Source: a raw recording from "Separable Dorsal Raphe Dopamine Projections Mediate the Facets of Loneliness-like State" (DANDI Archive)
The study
The authors image central amygdala neurons in freely moving DAT-Cre mice to ask how dorsal raphe dopamine input and 24 h of social isolation affect the way these neurons represent social and non-social stimuli. Dopamine neurons express red-light-gated ChrimsonR or, as control, tdTomato.

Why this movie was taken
It is one session of many, not picked for what it shows. Male C400 (intermediate rank, ChrimsonR) is group-housed, red light off; the same mouse also has light-on and isolated sessions. Sessions have 5 min of arena exploration, then 10 min with a juvenile mouse and an object under cups. This clip starts 8.1 min into 16 min, by protocol in the second phase; approach times are not given. Neurons express GCaMP7f (brighter when active), seen by one-photon miniature microscope through a GRIN lens. Left: band-pass filtered, motion-corrected fluorescence. Right: same field minus each pixel's 25th percentile in the clip. Any outer ring is the lens rim, which can flicker with motion; dark halos round active cells come from the filter. 200 frames, 6 raw frames averaged each (about 0.3 s), 0 to 59.7 s; scale not recorded.

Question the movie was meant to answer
Which central amygdala neurons change activity in this unstimulated, group-housed session, when, and do they do so together or separately?

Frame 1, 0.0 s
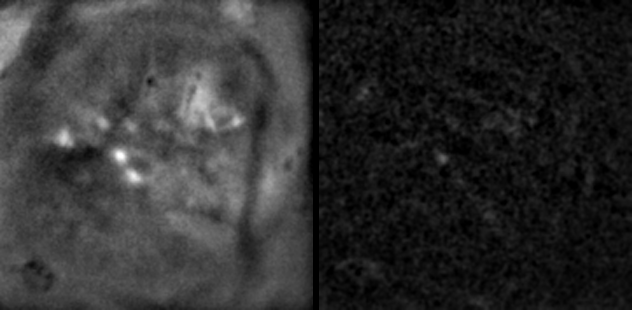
Central amygdala neurons are mostly GABAergic. In other work they inhibit one another locally, combine sensory and valence signals from the basolateral amygdala, insula and parabrachial nucleus, and send output to brainstem and hypothalamic targets that shape defensive, appetitive and social behaviour. Dorsal raphe dopamine neurons also project here, and ChrimsonR would let red light drive them. With the light off and the mouse group-housed, any activity here reflects the circuit's own inputs and ongoing dopamine tone, while a juvenile and an object are available to explore. When a neuron fires, calcium entry brightens GCaMP7f within tens to hundreds of milliseconds and the signal then decays, so a burst should appear as a quick rise and slower fall, without resolving single spikes.

At the start the visible population is near its resting level. Two neighbouring cells, a third to one side and a diffuse patch across the field are bright in the filtered view, but most vanish once each pixel's baseline is subtracted, so their brightness is probably high resting calcium, strong expression or out-of-focus neuropil. Only one cell of the adjacent pair stays modestly above baseline, suggesting weak or decaying activity, while its partner is nearly silent. The dark bands are probably blood vessels or tissue folds.

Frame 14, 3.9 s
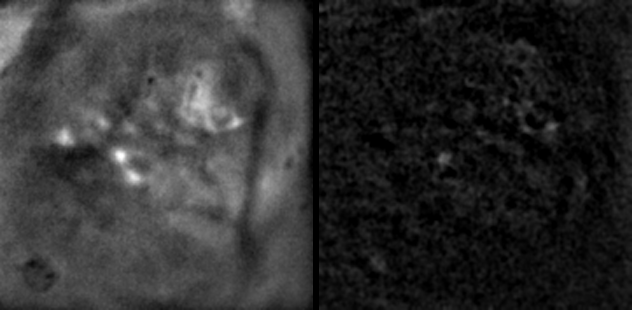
The imaged central amygdala population stays quiet, with no burst-like calcium transient over these four seconds. The one cell of the adjacent pair that began slightly above baseline remains so throughout, while its partner stays near its own baseline. GCaMP7f would be expected to dim noticeably over this time after a single burst, so the earlier idea of decaying activity now looks less likely. Low, sustained firing is a better guess, although slight tissue displacement could contribute.

At the edge of the diffuse patch, a small spot becomes visible by about 1.8 s and stays weakly raised. It could be a neuron starting to fire, but thin bright and dark contours appear beside it from 1.2 s, as expected if the brain shifts slightly under the lens, so I would not yet count it as activity. Nothing here shows neurons being recruited together, and without approach times this quiet cannot be tied to behaviour.

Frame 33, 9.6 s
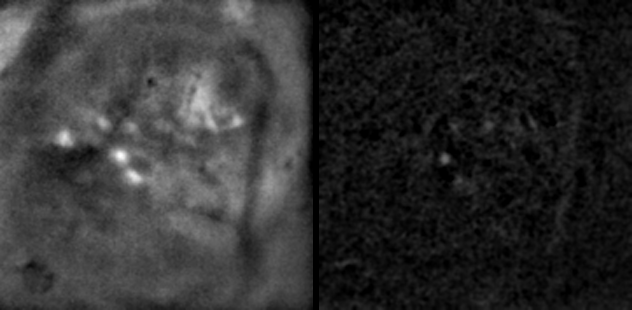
The central amygdala population still shows no clear burst, and the brighter cell of the adjacent pair remains the only candidate for activity. Its GCaMP7f signal stays raised throughout, dipping by only about a quarter to a third between 5.7 and 6.3 s before returning by 6.6 s. That dip is no larger than slight tissue displacement could produce at this steep-edged spot, whereas the whole excess is several times larger. Steady low firing therefore remains a reasonable guess, though a slow change in resting calcium would look the same.

The partner rises only faintly, around 7.8 and 9.6 s, when the border of the dark band also brightens, so this is not good evidence that the two neurons fire together. The spot beside the diffuse patch is gone by 4.8 s and a thin curved edge appears there at 8.7 s, supporting brain movement rather than a neuron starting to fire.

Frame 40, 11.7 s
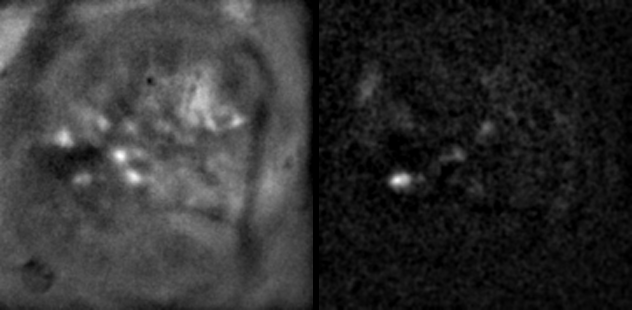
A central amygdala neuron fires the first clear burst of the clip. This cell, below the dark band and to one side of the adjacent pair, rises gently from about 10.8 s, reaches a fifth of its peak by 11.1 s, then quadruples to become the strongest signal in the field by 11.7 s. It also appears as a new spot in the filtered view while its surroundings hold still, so displacement cannot easily explain it. A little firing, then a run of spikes opening voltage-gated calcium channels, probably drives this rise.

By 11.7 s two weaker sources brighten, one immediately beside the pair's brighter cell and one toward the diffuse patch. Their near-coincidence suggests a small group receiving shared excitation or released from local inhibition, but one frame cannot establish that. The pair's brighter cell stays modestly raised until 11.4 s, then fades, perhaps partly through the filter's dark halo. A diffuse, elongated signal in the outer field began earlier, by 10.8 s, and is probably out-of-focus cells or neuropil.

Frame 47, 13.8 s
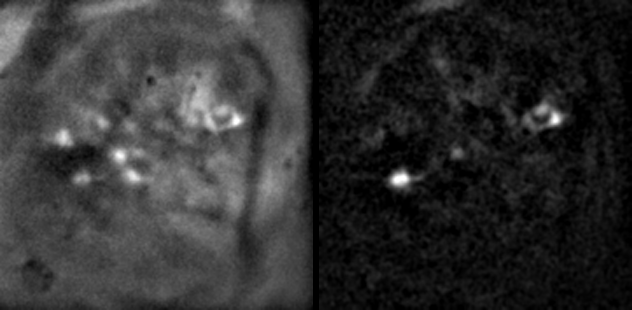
The neuron that burst at 11.7 s fires again, showing repeated bursting rather than one prolonged event. Its GCaMP7f signal decays through 13.2 s as calcium is cleared, then jumps by 13.5 s above the first peak and stays high at 13.8 s. A thin extension from its soma toward the adjacent pair brightens with it, probably a proximal dendrite in which spikes also open calcium channels.

Of its two weaker companions, the one beside the pair fades and returns at 13.5 s, whereas the one toward the diffuse patch fades without a clear return. Shared input therefore remains plausible for the first, but the group does not act as a fixed unit.

At 13.8 s a ring of signal appears abruptly at the patch's edge, about 0.3 s after the second burst begins. It could be one neuron with indicator excluded from its nucleus, or several cells clustered together. Faint streaks at the rim suggest slight movement, but the ring's strong brightening favours real activity.

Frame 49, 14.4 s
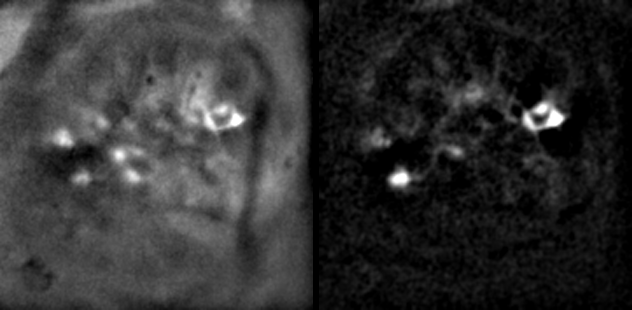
Activity now spreads across the central amygdala field within about a second. After the first neuron and its companion rise at 13.5 s, the ring at the edge of the diffuse patch climbs steeply from 13.8 s, a broad soft source between ring and pair rises between 13.8 and 14.1 s, and the bright cell that lay apart from the pair brightens from 14.1 s, clearly by 14.4 s. These onsets differ by a few hundred milliseconds, but so many sites rising together suggests shared excitation or a common release from inhibition. The rises far exceed what slight displacement could give.

The ring's fast rise fits spiking that loads calcium faster than it is cleared. Its parts do not rise identically: one lobe peaks by 14.1 s, the others by about 14.4 s. A thin process at its base supports neuronal activity over movement. The ring is nearly three times as wide as the bursting soma, so several tightly packed cells, or a soma with thick dendrites, now seem likelier than one nucleus-excluded cell.

The first neuron is still climbing. A faint curved process runs from near its dendrite to the companion beside the pair, which brightens and elongates by 14.4 s. That companion may therefore be part of the same neuron, weakening the earlier idea of two cells sharing input.

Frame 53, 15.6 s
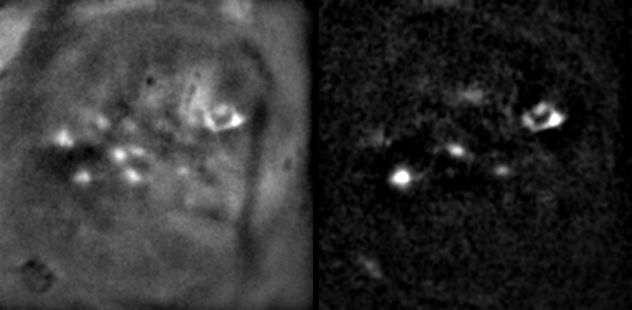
The near-joint activation crests and starts to subside. The distant bright cell peaks at 14.7 s, its first burst, and falls by half by 15.6 s. The first neuron and the companion both keep climbing to a shared peak at 15.0 s, the first neuron well above its 13.8 s level. The pair have risen in step since 11.7 s, which favours shared excitation. The companion condenses into a soma-sized oval of its own while the curved process between them fades, so my suggestion that they are one neuron looks less likely, though their matched timing keeps it possible.

The ring is declining, probably because spiking has slowed and calcium is being pumped out. One lobe has lost about half its peak while the outer corner keeps nearly three quarters. This unequal decay favours several packed cells, although different compartments of one neuron could also clear calcium at different rates.

At 15.6 s another compact source appears between the companion and the long dark band, also visible in the filtered view, so a further neuron is probably starting to fire, after the others have peaked.

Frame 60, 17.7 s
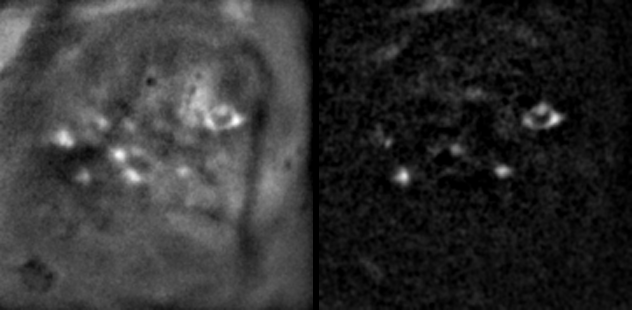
The fourth neuron, between the companion and the long dark band, completes a brief burst while most of the other active cells wind down. Its GCaMP7f signal climbs from weak at 15.6 s to a peak near 16.2 s, then halves over about two seconds, the quick rise and slower decay expected when a short run of spikes loads calcium that is then pumped out. It rises as the earlier bursting neuron and the companion decline, so it was recruited separately. Local inhibition could contribute to such staggering, but separate inputs explain it equally well.

The first neuron and the companion decline together, each keeping a little under two fifths of its 15.0 s peak at 17.7 s, so they share their fall as well as their rise. The ring keeps about half of its peak. Its outer corner now dims too and its lobes look more even, weakening my argument from unequal decay that it contains several cells. The distant bright cell, which had faded since 14.7 s, turns up again at 17.7 s, so it is probably firing anew. Faint brightening near the rim from 16.8 s probably reflects slight brain movement.

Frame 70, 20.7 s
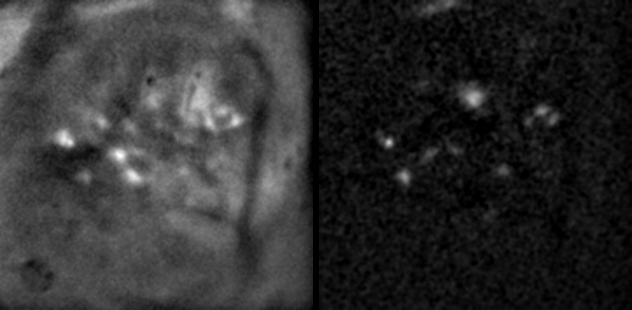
Two central amygdala neurons on either side of the dark band brighten within about half a second of each other, and the diffuse source follows about 1.5 s later. The distant bright cell, rising from 17.7 s, is far above its baseline by 18.3 s in its second burst, about twice its 14.7 s peak; its brightness at the start was therefore not just out-of-focus signal. The first bursting neuron interrupts its decline with a smaller rise at 18.3 s, so it probably fired again rather than only clearing calcium. This near-coincidence suggests shared input, but a single pairing could be chance. Both decline by 20.7 s.

The diffuse source, on the far side of the field from the bursting neuron, had risen at 14.1 s and kept a weak residue. It fires again from about 19.2 s, rises steeply to 19.8 s, then eases slowly. Its soft, broad outline suggests a deeper neuron blurred by one-photon imaging, or several cells with active neuropil.

The ring and the fourth neuron keep fading, consistent with calcium clearance. A weak streak near the pair's brighter cell at 20.7 s is too faint to call firing.

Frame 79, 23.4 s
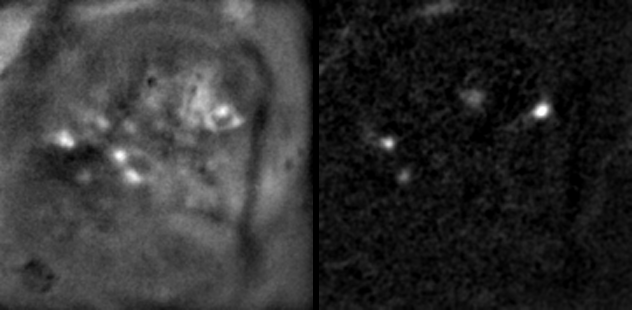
Two distant central amygdala neurons burst almost together, one inside the ring and the other the bright cell that fired at 18.3 s. Both rise from fading residual signals at 21.6 s; by 22.2 s the ring lobe is at its peak, while the bright cell is strong and tops out a frame later. Both then dim by 23.4 s as calcium is probably cleared. Such near-simultaneous onset across the field suggests shared input or a common release from inhibition, though one coincidence could be chance.

The first bursting neuron does not join and keeps fading, so its pairing with the bright cell at 18.3 s was not a fixed partnership.

Within the ring, one soma-sized lobe far outshines the others, which are almost gone by 23.4 s. This strengthens the case for several packed cells, since a single nucleus-excluded soma should brighten around its whole rim.

The diffuse third source declines slowly, and the fourth neuron returns to baseline. The weak streak near the pair disappears by 22.2 s without becoming a burst.

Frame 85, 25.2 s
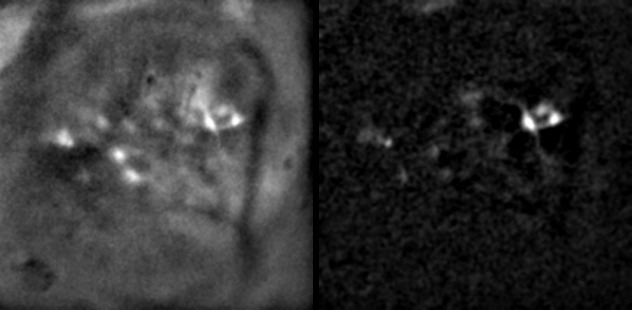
Within the ring, activity passes from one part to others: the soma-sized lobe that burst at 22.2 s keeps dimming as calcium is cleared, while the inner lobe and outer corner fire strongly by 25.2 s. Both are only weakly raised from 23.7 to 24.6 s; the inner lobe leads at 24.9 s, then both jump within one frame. These opposite time courses make at least two neurons in the ring very likely, although the filter's dark surround may exaggerate the first lobe's fall.

Thin processes light up from the inner lobe, one toward the diffuse third source and one from the ring's base, as at 14.4 s. They are probably dendrites carrying calcium during strong spiking. The inner lobe and outer corner may be two co-driven cells or one neuron's soma and thick dendrite. The outer corner led at 13.8 s, so their order is not fixed.

A weak spot between the pair and the ring, near the source that brightened toward the patch at 11.7 s, rises in the same frame, so the drive may reach slightly beyond the ring. The distant bright cell, first bursting neuron and third source only fade.

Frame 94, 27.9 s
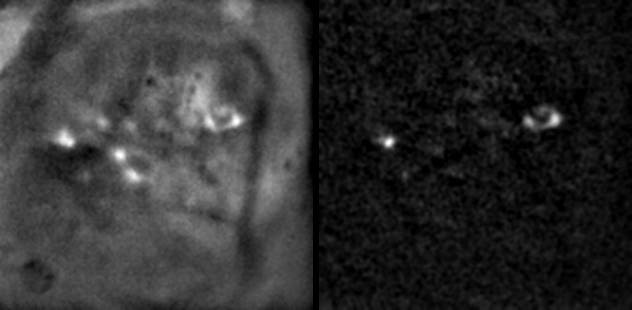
The distant bright cell starts its fourth clear burst, this time while the ring is winding down. Its GCaMP7f signal is low but still above baseline at 27.0 s, rises sharply by 27.6 s and climbs further by 27.9 s, as expected when renewed spiking opens calcium channels. No ring lobe rises with it, including the one that burst alongside it at 22.2 s, and the first bursting neuron stays near baseline. That earlier coincidence was therefore not a fixed partnership, and this cell can be recruited alone.

The ring stays strong through 25.8 s, then fades steadily over about two seconds. The thin processes lose their signal by 25.8 s, well before the thicker parts. This fits dendrites, whose high surface-to-volume ratio probably lets pumps clear calcium faster, although thin, weak signals also fall below detection sooner. The inner lobe dims faster than the outer corner at first, then both look similar, so this still cannot tell two cells from one neuron's compartments. The diffuse third source sinks almost to baseline.

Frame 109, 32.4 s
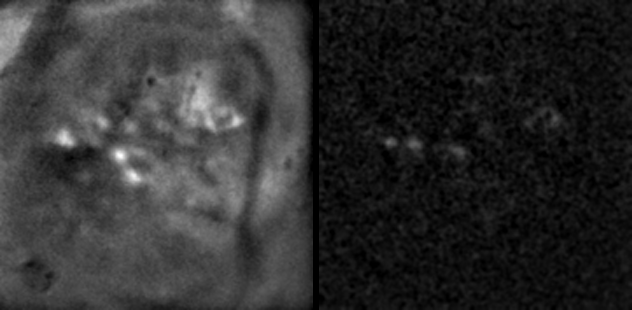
The central amygdala population moves from strong bursts to weaker events. The distant bright cell stops climbing after 27.9 s and fades, keeping about a third of its signal at 32.4 s, as expected if its burst was brief and calcium is being cleared. The ring keeps sinking and is almost at baseline by 32.4 s, with no lobe firing again.

As these cells quiet, two sources brighten together between the bright cell and the ring. The companion neuron, beside the pair's brighter cell, jumps from baseline within one frame at 29.4 s to about a third of its 15.0 s peak and then holds most of that level through 32.4 s, which suggests a few spikes followed by low-rate firing. The softer source over the dark band begins to rise in the same frame, builds by 30.0 s and strengthens again by 31.8 s. The field hardly moves here and the companion's step is far larger than displacement could give, so a weak joint onset is likely, though one coincidence could be chance.

A compact spot between the ring and the pair, at the site that brightened toward the patch at 11.7 s, rises briefly around 30.9 to 31.2 s and is gone by 32.4 s. Its return at the same place suggests a neuron rather than neuropil.

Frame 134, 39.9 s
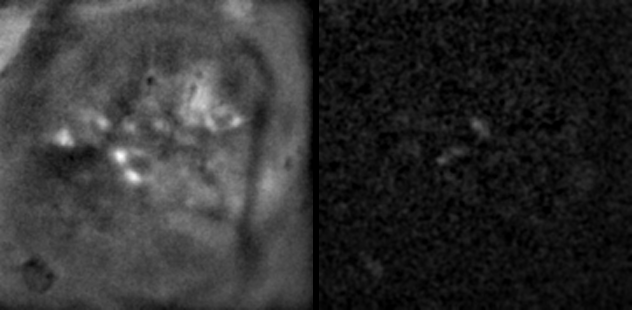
The companion neuron beside the pair's brighter cell fires the only strong burst of this interval, and it fires alone. Its GCaMP7f signal, soft at 32.4 s, becomes a bright soma-sized oval by 33.6 s, peaks by 33.9 s, halves in about two seconds and keeps about a fifth at 38.7 s, which fits a brief run of spikes followed by calcium clearance. The weak signal it carried from 29.4 s was therefore probably low-rate firing that preceded this burst. The first bursting neuron, which rose and fell with it around 15 s, stays at baseline, so the two are separate cells. The source over the dark band fades, and the ring shows only a faint spot at its outer corner.

The pair's brighter cell rises weakly twice, gradually around 35 to 36.6 s, when slight movement contributes, and more abruptly at 39.3 s, when the field holds still. Both return close to its level in the first 11 s and appear at the same spot beside its soma, so weak firing in this cell, or in a process or small neighbour there, is likely.

By 39.9 s a compact source rises between the pair and the ring, also visible in the filtered view, at the site that brightened briefly at 11.7, 25.2 and 31.2 s. A neuron there is probably starting to fire.

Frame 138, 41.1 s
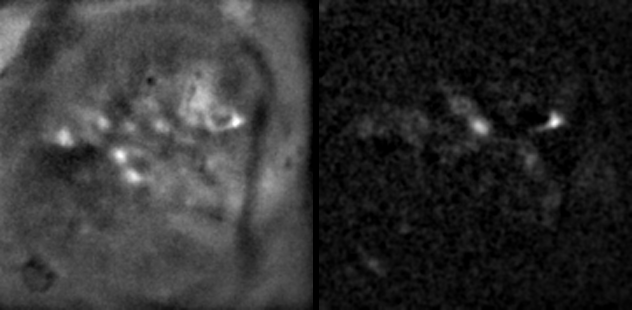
The compact neuron between the pair and the ring builds up over about a second, and the ring's outer corner then fires abruptly. The compact cell's GCaMP7f signal climbs from 39.9 s and levels off by 40.8 to 41.1 s, a ramp that suggests continuing spiking rather than one brief burst. The outer corner is near baseline at 40.5 s, barely raised at 40.8 s and the brightest source by 41.1 s, so the two overlap but do not start together.

A thin process, probably a dendrite, extends from the outer corner along the ring's base, while the inner lobe shows no matching burst. This favours two separate neurons there, although the filter's dark surround could hide weak activity.

Softer signals emerge by 40.8 s beside the compact neuron, below the ring and toward the distant bright cell. Their shared timing hints at a wider input reaching cells and neuropil, but a flickering streak elsewhere means slight movement may contribute. The small spots at the companion fade, so no burst developed there.

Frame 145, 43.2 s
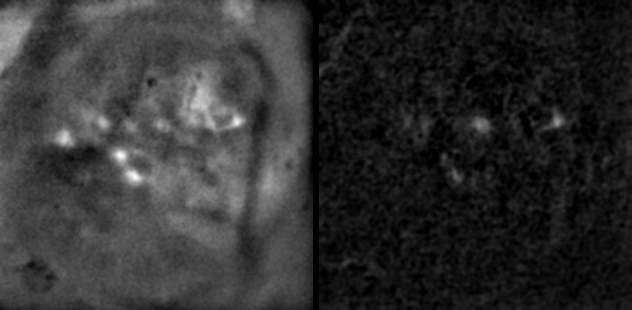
The ring's outer corner finishes a brief burst and starts clearing calcium, while the compact neuron between the pair and the ring winds down more slowly. The outer corner's GCaMP7f signal peaks at 41.4 s and falls to about half by 43.2 s. The compact neuron dims by 41.7 s, then declines only gently, so some low-rate spiking probably continues there.

The inner lobe stays dark even as the outer corner fades and its filter halo shrinks, which strengthens the case for two separate neurons. The dendrite-like process along the ring's base dims but remains visible with its soma, so the rapid loss of process signal at 25.8 s was not a fixed property.

The soft signals beside the compact neuron and below the ring are nearly gone by 42.0 s, suggesting a brief, weak shared input to neuropil or deeper cells. At 43.2 s the pair cell farther from the bright cell brightens within one frame. Thin contours across the field show slight brain movement at the same moment, but the jump is about ten times what that movement should produce at this cell, so weak firing is the likelier reading.

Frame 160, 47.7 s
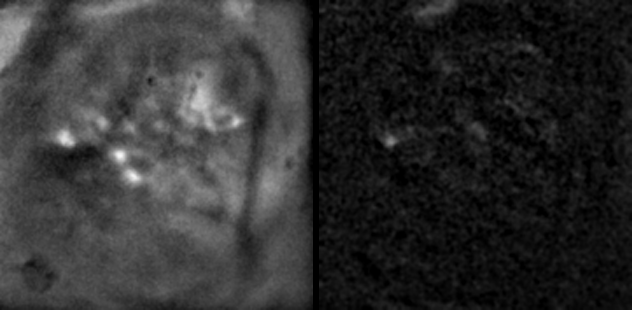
The compact neuron between the pair and the ring sustains its activity longest, while the rest of the visible population returns toward baseline. Its GCaMP7f signal holds near half its peak from 43.2 to 46.5 s, with a slight rise at 45.6 s, then dims from 46.8 s. Calcium from a single brief burst at 40 to 41 s should have fallen further by then, so continued low-rate spiking is the likelier explanation. The ring's outer corner fades to near baseline by 46.2 s without firing again, and its dendrite-like process disappears from view first. The two cells therefore overlapped at onset but stopped independently.

The pair cell that brightened at 43.2 s fades over the next few seconds. Its quick rise and slow fall resemble a weak calcium transient, so it probably fired a few spikes.

At 47.7 s the distant bright cell is brightening again, after a first weak rise at 47.4 s. Rim and dark-band contours brighten in the same frame, but the cell's rise is several times larger than such movement could cause, so a fifth burst is probably beginning.

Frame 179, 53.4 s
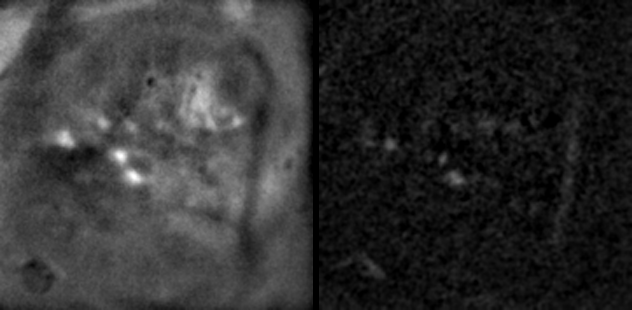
The distant bright cell fires its fifth clear burst, essentially alone. Its GCaMP7f signal climbs from 47.4 s to a peak near 48.9 s, then halves over about 2.4 s and keeps fading to 53.4 s as spiking probably stops and calcium is cleared. A faint extension toward the centre of the field is visible at 48.6 and 49.5 s but gone by 50.4 s, probably a proximal dendrite or nearby neuropil.

At 51.3 s, while the field holds still, the pair cell farther from the bright cell jumps within one frame and then stays raised through 53.4 s. It had risen to a similar height at 43.2 s but faded within seconds, so this time it probably keeps firing at a low rate. The compact neuron between the pair and the ring, down to about a fifth of its peak, brightens modestly at the same moment. The two may share input, though a single weak coincidence could be chance.

The pair's brighter cell also rises by 52.8 s. Streaks along the dark band and near the lens edge show movement by 53.4 s, which accounts for part of that spot but not for the step at 51.3 s. The ring shows no burst.

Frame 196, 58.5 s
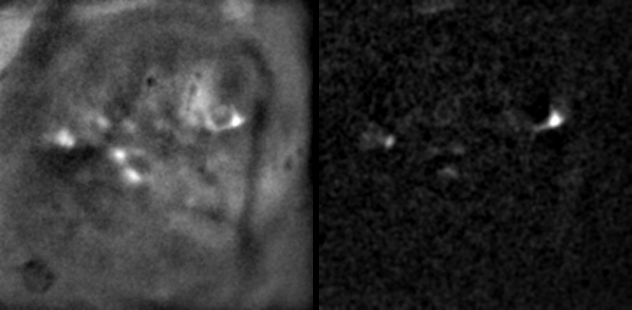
Two central amygdala neurons fire one after the other: first the distant bright cell, then the ring's outer corner. The bright cell's GCaMP7f signal is weak at 55.2 s, jumps by 55.5 s and fades from 56.1 through 58.5 s, a sixth burst followed by calcium clearance. The strongest signal is a compact spot on its centre-facing side, so a close neighbour could contribute. The movement contours weaken as this spot brightens, which favours firing over displacement.

The outer corner is still near baseline at 57.9 s, rises at 58.2 s and is the strongest source by 58.5 s, more than two seconds after the bright cell's onset. Its dendrite-like process along the ring's base lights up again, while the inner lobe shows no burst. This repeats the 41 s pattern and supports two separate neurons, within the limits of the filter's halo.

The pair cell that stepped up at 51.3 s declines slowly but is still raised at 58.5 s, which fits continued low-rate firing, while its partner returns close to baseline. Recruitment here is again staggered rather than joint.

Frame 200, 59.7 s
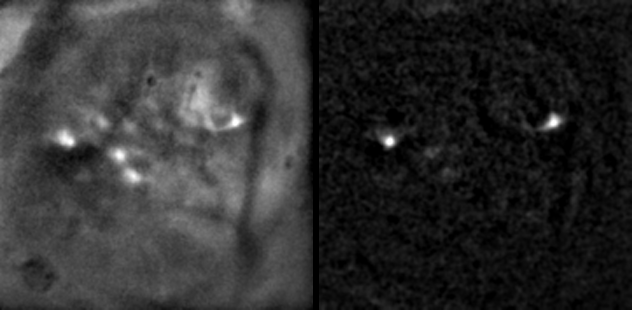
The distant bright cell fires again while the ring's outer corner is still active, so the two overlap without starting together. The bright cell's GCaMP7f signal has faded to a small spot by 58.8 s, jumps at 59.1 s and stays high to the end, a probable seventh burst. Faint contours near the long dark band suggest slight movement, but the compact, sustained rise favours spiking, in this cell or its close neighbour. It now follows the outer corner, having preceded it at 55.5 s, so neither cell consistently leads. The first bursting neuron brightens faintly at 59.1 s, too weakly to call a burst.

The outer corner stays strong through 58.8 s, then dims as calcium is probably cleared. Its dendrite-like process reaches farther along the ring's base at 59.1 to 59.4 s, then weakens. The pair shows no new burst, with one cell still slightly raised.

Over the clip, several neurons burst repeatedly. Around 13.5 to 14.4 s the first neuron, its companion, the ring, the diffuse source and the bright cell all rose within about a second; later onsets were mostly single or in pairs whose partners changed. That suggests varied inputs with occasional wider shared drive, but their link to behaviour remains unknown.

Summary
Central amygdala neurons, mostly GABAergic, combine sensory and valence inputs and inhibit one another locally. With the light off, GCaMP7f reports activity driven by the circuit's own inputs. One cell of the adjacent pair was weakly raised for the first 11 s; otherwise the population was quiet. One neuron then burst at 11.7 and 13.5 s with weaker rises in its companion, and within about a second of the second burst the ring, a diffuse source and the distant bright cell joined. These sites peaked between 14.1 and 15.0 s. A fourth neuron followed at 16.2 s.

Activity then became sparser. The bright cell burst again at 18.3 s as the first neuron strengthened, the diffuse source at 19.8 s, the bright cell with one lobe of the ring at 22.2 s, and other parts of the ring at 25.2 s. The bright cell fired at 27.6 s, the companion weakly at 29.4 s and strongly at 33.6 s, a longer-lasting compact neuron from 39.9 s, and the ring's outer corner at 41.1 s. The bright cell fired again at 48.6, 55.5 and probably 59.1 s, seven bursts in all, and the outer corner by 58.5 s. The pair cell farther from the bright cell stepped up weakly at 43.2 and 51.3 s. Fast rises and falls with half-times of about two to four seconds fit spike-driven calcium entry followed by tapering firing and clearance.

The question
The movie answers this partly. It shows which neurons change activity and when, at the times above. Both patterns occur. Around 13.5 to 14.4 s five sites (first neuron, companion, ring, diffuse source, bright cell) began to rise within about a second; counting the ring as one, so many onsets that close came up in only about 1 to 3% of random time shifts of each site's bursts. Outside that episode near-simultaneous onsets, such as 18.3 and 22.2 s, were no more frequent than chance and had different partners, so no fixed ensemble is evident. One wider episode in one minute cannot show how often shared drive occurs or what causes it. Cell counts remain uncertain because of blur, movement and filter halos. Baseline subtraction hides steady firing, and no approach times link bursts to the juvenile or object.

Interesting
1. Parts of the ring fire in changing combinations: all at 14.4 s, one lobe at 22.2 s, inner lobe then outer corner at 25.2 s, outer corner alone at 41.1 and 58.5 s. This could mean clustered neurons with partly shared input, or compartments of one cell. The ring is nearly three somata wide, and I am fairly confident it holds several neurons. Two-photon imaging or source extraction across the session would test this.

2. The compact neuron stays raised from about 40 to 47 s, sinks to about a fifth of its peak, and brightens again at 51.3 s; the same site also rose briefly at 11.7, 25.2 and 31.2 s. Its initial decay lies within the range of other sources, so its long activity probably reflects repeated firing rather than unusually slow calcium. A different cell type or persistent input could underlie that. Confidence is moderate. Cell-type-specific GCaMP, and slice recordings from the same types, would help.

3. The adjacent pair stays bright in the filtered view throughout yet shows only weak events: the nearer cell in the first 11 s and at 39.3 s, the farther at 43.2 and 51.3 s. These exceed what movement should produce, so low-rate firing is likely. The constant brightness could be steady firing, high resting calcium or strong expression; I cannot choose between them. Comparing the pair across light-on and isolated sessions, and measuring expression with a calcium-insensitive label, would test it.

